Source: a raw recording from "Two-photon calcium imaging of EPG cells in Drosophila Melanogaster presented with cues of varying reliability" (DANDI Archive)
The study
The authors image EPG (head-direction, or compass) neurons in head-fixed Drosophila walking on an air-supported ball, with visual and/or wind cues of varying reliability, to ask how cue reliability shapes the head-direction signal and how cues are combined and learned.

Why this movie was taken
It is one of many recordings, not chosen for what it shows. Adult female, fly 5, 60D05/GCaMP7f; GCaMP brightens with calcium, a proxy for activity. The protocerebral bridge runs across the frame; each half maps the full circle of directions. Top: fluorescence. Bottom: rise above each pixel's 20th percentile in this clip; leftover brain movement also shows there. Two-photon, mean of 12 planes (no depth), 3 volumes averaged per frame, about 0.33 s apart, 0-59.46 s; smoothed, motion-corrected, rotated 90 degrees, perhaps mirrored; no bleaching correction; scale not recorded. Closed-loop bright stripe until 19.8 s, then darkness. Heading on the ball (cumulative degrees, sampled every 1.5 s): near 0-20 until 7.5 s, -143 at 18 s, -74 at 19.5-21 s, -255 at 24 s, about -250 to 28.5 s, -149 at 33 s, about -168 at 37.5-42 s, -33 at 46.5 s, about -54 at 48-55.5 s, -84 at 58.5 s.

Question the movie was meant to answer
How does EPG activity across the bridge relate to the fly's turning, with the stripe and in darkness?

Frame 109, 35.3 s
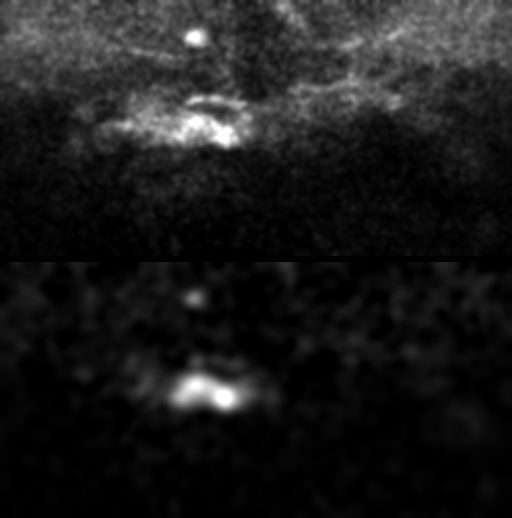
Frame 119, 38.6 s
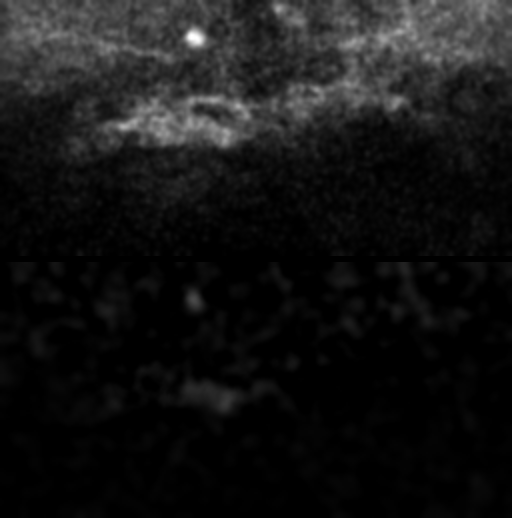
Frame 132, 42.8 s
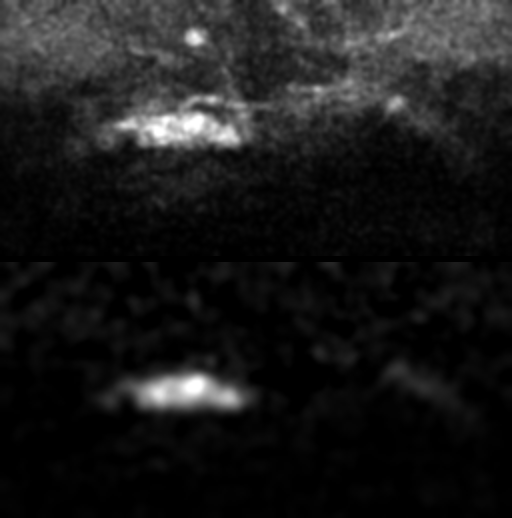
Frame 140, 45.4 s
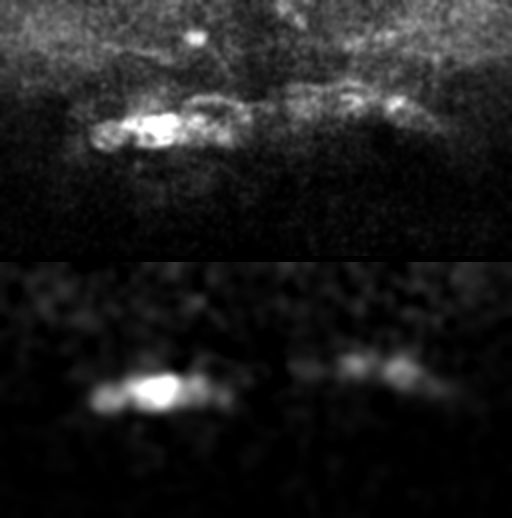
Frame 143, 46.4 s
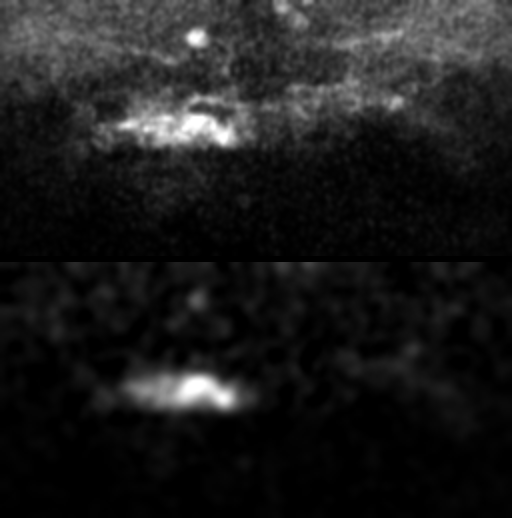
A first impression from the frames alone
Compass bump drops to near baseline, then reignites in the same place. Frames: EPG calcium in the medial glomeruli is a trace at 38.6-38.9 s, barely detectable at 40.5 s, and bright in nearly the same glomeruli by 42.5 s. No stripe is present to restore the position, and sampled heading stays near -168 degrees. Established: recurrent ring networks need ongoing activity to hold a position. Inference: either EPG firing below the GCaMP detection limit, or partner cells such as PEN or Delta7, keeps the memory while EPG calcium looks silent. Low locomotor arousal is a likely reason for the fade. Return to one of a few favoured sites could mimic memory.

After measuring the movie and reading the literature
Fly compass dims at rest, returns nearby
When this fly stopped turning in the dark, its brain's compass signal faded to a faint trace for about three seconds and brightened again in the same place, but in this fly alone we cannot tell a remembered direction from a favoured spot.

The test that most matters to the memory idea did not pass in this fly. If each quiet period's starting place is paired with the ending place of another, the error rises only from 13 to 23 degrees (3 bouts, p = 0.33). So within this clip, return to the same place cannot be told from return to a favoured site. Pooling 9 rule-defined bouts from 3 flies does favour each bout's own starting place (18 vs 64 degrees, p = 0.007); the other flies alone reach only p = 0.083.

The event itself is real. With heading flat near -168 degrees in darkness, the bump's region fell from about 146 raw units to about 83 for three seconds and reached 155 by 42.5 s; phase was 259 degrees before and 263 on return. Surrounding tissue, texture and registration stayed steady.

Whether the bump went out is less clear. About 14 to 30% of it remains, and the excess over a later trough exceeds all 65 control blocks. But the neighbouring bin differs by -14.3 units, and one of four baselines moves the trough phase to 174 degrees. A faint residual bump is the likelier reading, not a demonstrated one.

Dimming at rest is the firmest result: 11 of 11 rule-defined bouts in 5 flies dimmed, and 10 of 11 brightened again. Place was kept within 25 degrees in 7 of 11; the others moved 66, 54, 27 and 27. Amplitude follows turning in 4 of 6 movies and not in 2. One recorded movie had no quiet bout.

Could processing have made this? Averaging 12 planes and 3 volumes, and smoothing, dilutes and blurs the signal. That can hide a weak bump and, with the linear panel, make the trough look empty. It should not create a fade and recovery confined to the bridge while nearby tissue holds steady, although single planes could not be checked. The 60 s excerpt limits the count and probably the range of favoured sites. Heading sampled every 1.5 s hides small turns and all forward walking.

The ingredients are in print. The nearest paper opened, PMC9729112, reports that bump amplitude follows rotational speed and depends on ExR2 dopamine neurons; PMC5440168 shows intensity rising with angular velocity; the source states that the bump is stable when the fly is not moving and excludes immobile periods from key measures. Left as new is one deeper fade in one fly, at 48-55.5 s, with undecodable position (R = 0.60) and a return 23 degrees away. Mechanism is untested throughout.

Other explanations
1. Favoured site or bump clustering rather than memory, in this fly. For: swapping bouts gives p = 0.33 in the main movie; dark-period phases cluster (45 of 123 frames in one 45 deg bin); two bouts return at 263 and 267 deg (short return windows) although sampled heading differs by about 115 deg. Against: the dark-only random-pair null gives p = 0.025 (three bouts), and the pooled swap test across 3 flies gives p = 0.007. About 16%.
2. EPG cells truly silent, position held by partner cells or slow cellular state. For: the 48-55.5 s fade has no reliable phase (R = 0.60) but returns 23 deg away; the trough residual is baseline-sensitive. Against: excess fluorescence in the bump's bins in the named event; GCaMP can miss low firing. About 7%.
3. Focus, movement, bleaching or display artefact. Against: stable surrounding tissue, negligible shift, full recovery. The linear display makes the trough look emptier than it is. About 4%.
4. Direct effect of darkness. Against: bright bumps occur in the same darkness, and bouts with a stripe also dim. About 3%.

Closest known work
Nearest: PMC9729112 (Nature 2022; opened). Same: EPG bump amplitude correlates with rotational speed (Fig. 4d caption), said to confirm earlier reports; hyperpolarizing ExR2 neurons almost eliminates the correlation. Differs: population averages; no single fade to near baseline and return in the passages read.
PMC12321575 (source; opened). Same: stable bump position during immobility stated as known. Differs: immobile periods excluded from key measures.
PMC5440168 (eLife 2017; opened). Same: E-PG bump intensity in the bridge rises with angular velocity; blocking P-EN output lowers amplitude. Differs: no fade-and-return event in the passages read.
PMC5529380 (opened). A model ring sustains a bump without cues; no such data.
PMC10881393 (opened). Standing-still periods excluded from several analyses; no equivalent event in the passages read.
Left as new: only the depth, with position briefly undecodable in one fade of one fly and a return 23 deg away. Seelig and Jayaraman 2015 and Green 2017 are recalled leads, not opened.

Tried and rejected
A trough/pre-fade profile correlation (r about 0.98) was dropped because subtracting the opposite-phase epoch inflates it. The idea that the fade itself set the display baseline was rejected: none of frames 119-128 is among the lowest 20% in the ROI. Nine bouts chosen by eye (mean shift 18 deg, pooled p about 0.0003) were replaced as the main count by 11 rule-defined bouts (mean 22 deg); the rule added bouts that moved 66 and 27 deg and lengthened one to 54 deg. The p about 0.0003 tests persistence against typical drift, much of it during turning, so it does not test memory against a favoured site; the swap test does. Maximum-pixel position jumps between fixed hot spots, so ring phase was used, with eight hand-drawn equal bins per half. A first run of the last script failed on syntax.

